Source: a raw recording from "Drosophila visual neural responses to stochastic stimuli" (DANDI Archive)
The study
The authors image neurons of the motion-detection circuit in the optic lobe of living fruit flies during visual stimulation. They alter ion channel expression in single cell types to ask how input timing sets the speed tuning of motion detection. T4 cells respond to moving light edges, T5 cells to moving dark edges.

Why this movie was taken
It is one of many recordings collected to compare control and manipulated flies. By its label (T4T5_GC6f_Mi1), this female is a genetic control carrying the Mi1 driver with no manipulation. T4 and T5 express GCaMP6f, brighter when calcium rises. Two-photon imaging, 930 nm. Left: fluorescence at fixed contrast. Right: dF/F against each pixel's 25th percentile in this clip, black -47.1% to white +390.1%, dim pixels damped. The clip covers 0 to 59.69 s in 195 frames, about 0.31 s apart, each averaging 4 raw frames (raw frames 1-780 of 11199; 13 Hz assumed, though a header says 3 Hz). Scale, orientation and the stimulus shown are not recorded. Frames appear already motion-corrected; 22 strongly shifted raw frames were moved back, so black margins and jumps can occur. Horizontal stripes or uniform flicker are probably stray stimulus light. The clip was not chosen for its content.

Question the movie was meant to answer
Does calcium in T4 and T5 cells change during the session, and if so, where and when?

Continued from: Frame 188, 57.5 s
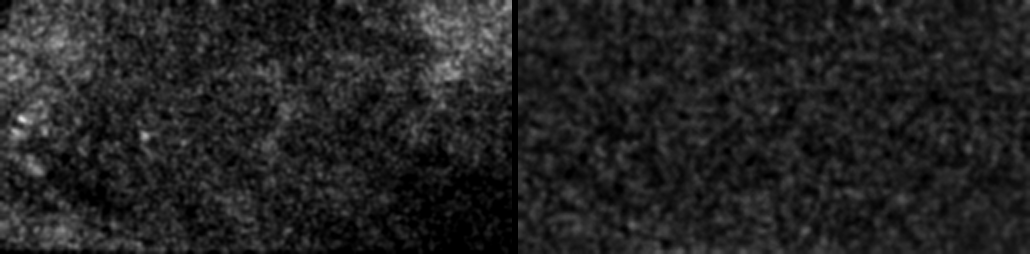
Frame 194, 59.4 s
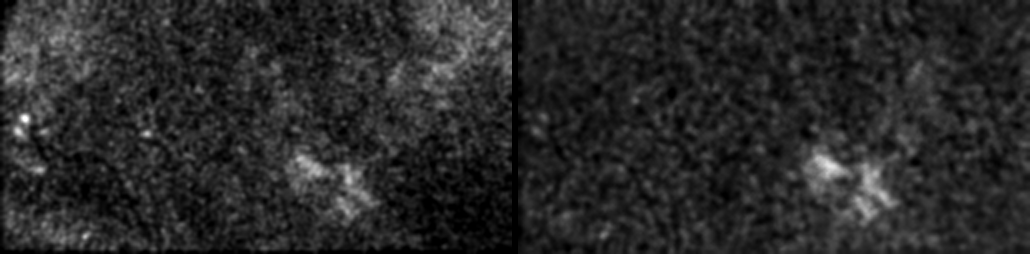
T4/T5 processes begin a fifth calcium episode here, after more than 9 s at rest. No local process stands out through 58.8 s. At 59.1 s a small patch with a brighter punctum rises in dim neuropil between the middle and the diffuse patch, probably lobula plate, and by 59.4 s that site is a strongly raised branched process, with a second compact group active beside it on the side toward the compact spots. The branching and clumping suggest terminals of neighbouring columns, probably driven by motion.

The pattern closely repeats the opening of the first sweep, at 11.4 s: the same part of the lobula plate, with a faint haze reaching toward the diffuse patch. A return of the same terminals after 48 s is hard to explain by a chance shift of the tissue, and the compact spots hold their places.

The uniform background also creeps up from about 57 s, before any calcium rise, as it did before the first sweep. That is probably stray light from a brightening screen, so a bright edge moving the same way as in the first sweep is the likely drive, and T4 the likely cells. Two time points of calcium cannot establish the direction alone.

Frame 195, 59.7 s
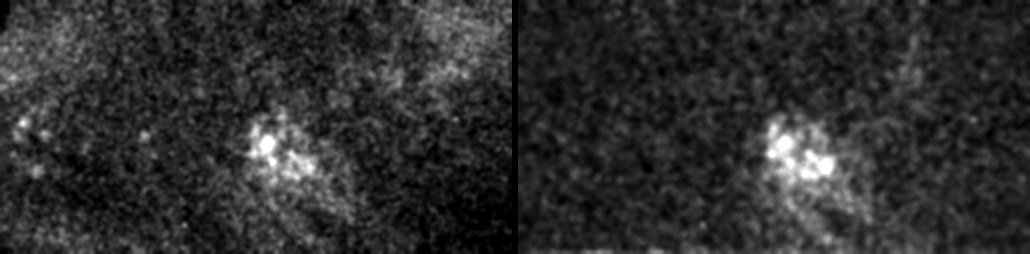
The fifth T4/T5 episode intensifies and advances toward the compact spots, the direction of the first sweep. The branched process that led at 59.4 s has fallen to a weak mesh. The compact group beside it stays in place and brightens to the top of the dF/F range, and a new cluster of puncta lights up just beyond it. This handover with overlap would fit an edge exciting one column after another, and the puncta are probably lobula plate terminals with strong calcium entry. The pattern nearly reproduces that of 11.7 s, so the same terminals are probably answering the same direction of motion. During the third episode, which travelled the other way, different processes fired in this part of the lobula plate.

The edge spots barely move. The branched process drops to about a third of its rise in 0.3 s, a fall that GCaMP6f decay can largely account for.

The clip ends mid-response. T4/T5 calcium therefore does change, in five brief, local episodes separated by rest. The first, second and fifth travel toward the compact spots, the third and fourth away from them. Motion drive is the likely cause, but without the stimulus record it remains unproven.

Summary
T4 and T5 neurons compare brightness changes at neighbouring points in the visual field. From other work, edges moving in a cell's preferred direction depolarise it, opening calcium channels; GCaMP6f reports the rise. Here, their calcium mostly stayed at rest, interrupted by five local episodes. The first (11.1 to about 16 s) swept from probable lobula plate through chiasm fibres to a border field, probably medulla layer 10. The second (22.2 to about 27 s) was weaker and travelled the same way, using oblique fibres and tissue by the upper compact spots, probably lobula. The third (31.4 to about 36 s) retraced the first in reverse, and the fourth (44.3 to about 49 s) retraced the second in reverse. The fifth began at 59.1 s like the first and was still strong when the clip ended. Between episodes calcium returned to baseline, as expected when excitation stops, calcium is cleared and GCaMP6f releases it. Successive columns driven by moving edges would probably produce the sweeps, bright edges in episodes one, three and five and dark edges in two and four.

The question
Yes, T4/T5 calcium changes during the session, in brief, local episodes. The movie answers whether, where and when clearly within this plane. The frame jumps at 11.1 to 11.4, 24.0, 35.1 to 35.4 and 46.5 to 46.8 s, but the realigned resting structures stay in register and the same processes recur, so depth movement is not the main cause. At 0.0 s dF/F is uniformly low; at 15.1 s activity lies by the compact spots, at 33.2 s in fibres and border mesh, at 46.2 s in a thin process and separate cluster, and at 59.7 s in puncta mid-field. The cause is only inferred: the stimulus is unrecorded, and T4, T5 and their subtypes are not separately labelled. A small uniform rise in the background that outlasts each sweep is probably screen light, not calcium. One control fly also says nothing about Mi1 manipulation.

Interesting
1. The uniform background steps up around episodes one and three and down around two and four, even in the dark corner beyond the labelled tissue; two other control flies show the same alternation. Strong activity in the medulla-side field accompanies the upward steps, and activity in the lobula-side tissue the downward ones. T4 answering bright edges and T5 dark ones would give this. I am fairly sure of the pattern, moderately of the cell types. Aligning to the stimulus record, or labelling T4 and T5 separately, would test it.

2. Episodes one and five, which travel the same way, light nearly the same lobula plate pattern (map correlation 0.91). Episodes one and three, which travel opposite ways, share chiasm fibres (0.60) but little of that pattern (0.20). Terminals of oppositely tuned subtypes ending in different layers would explain this. I am moderately sure, since only the opening of the fifth was recorded. Repeated sweeps in four directions would settle it.

3. At 26.2 s, late in the second, probably dark-edge episode, the corner of the medulla-side field roughly doubles its dF/F for about 1 s. It could be a weak T4 response to a dark edge, or fibres of other columns. This is tentative, because the site lies at the frame border. A wider field with T4 labelled alone would tell.

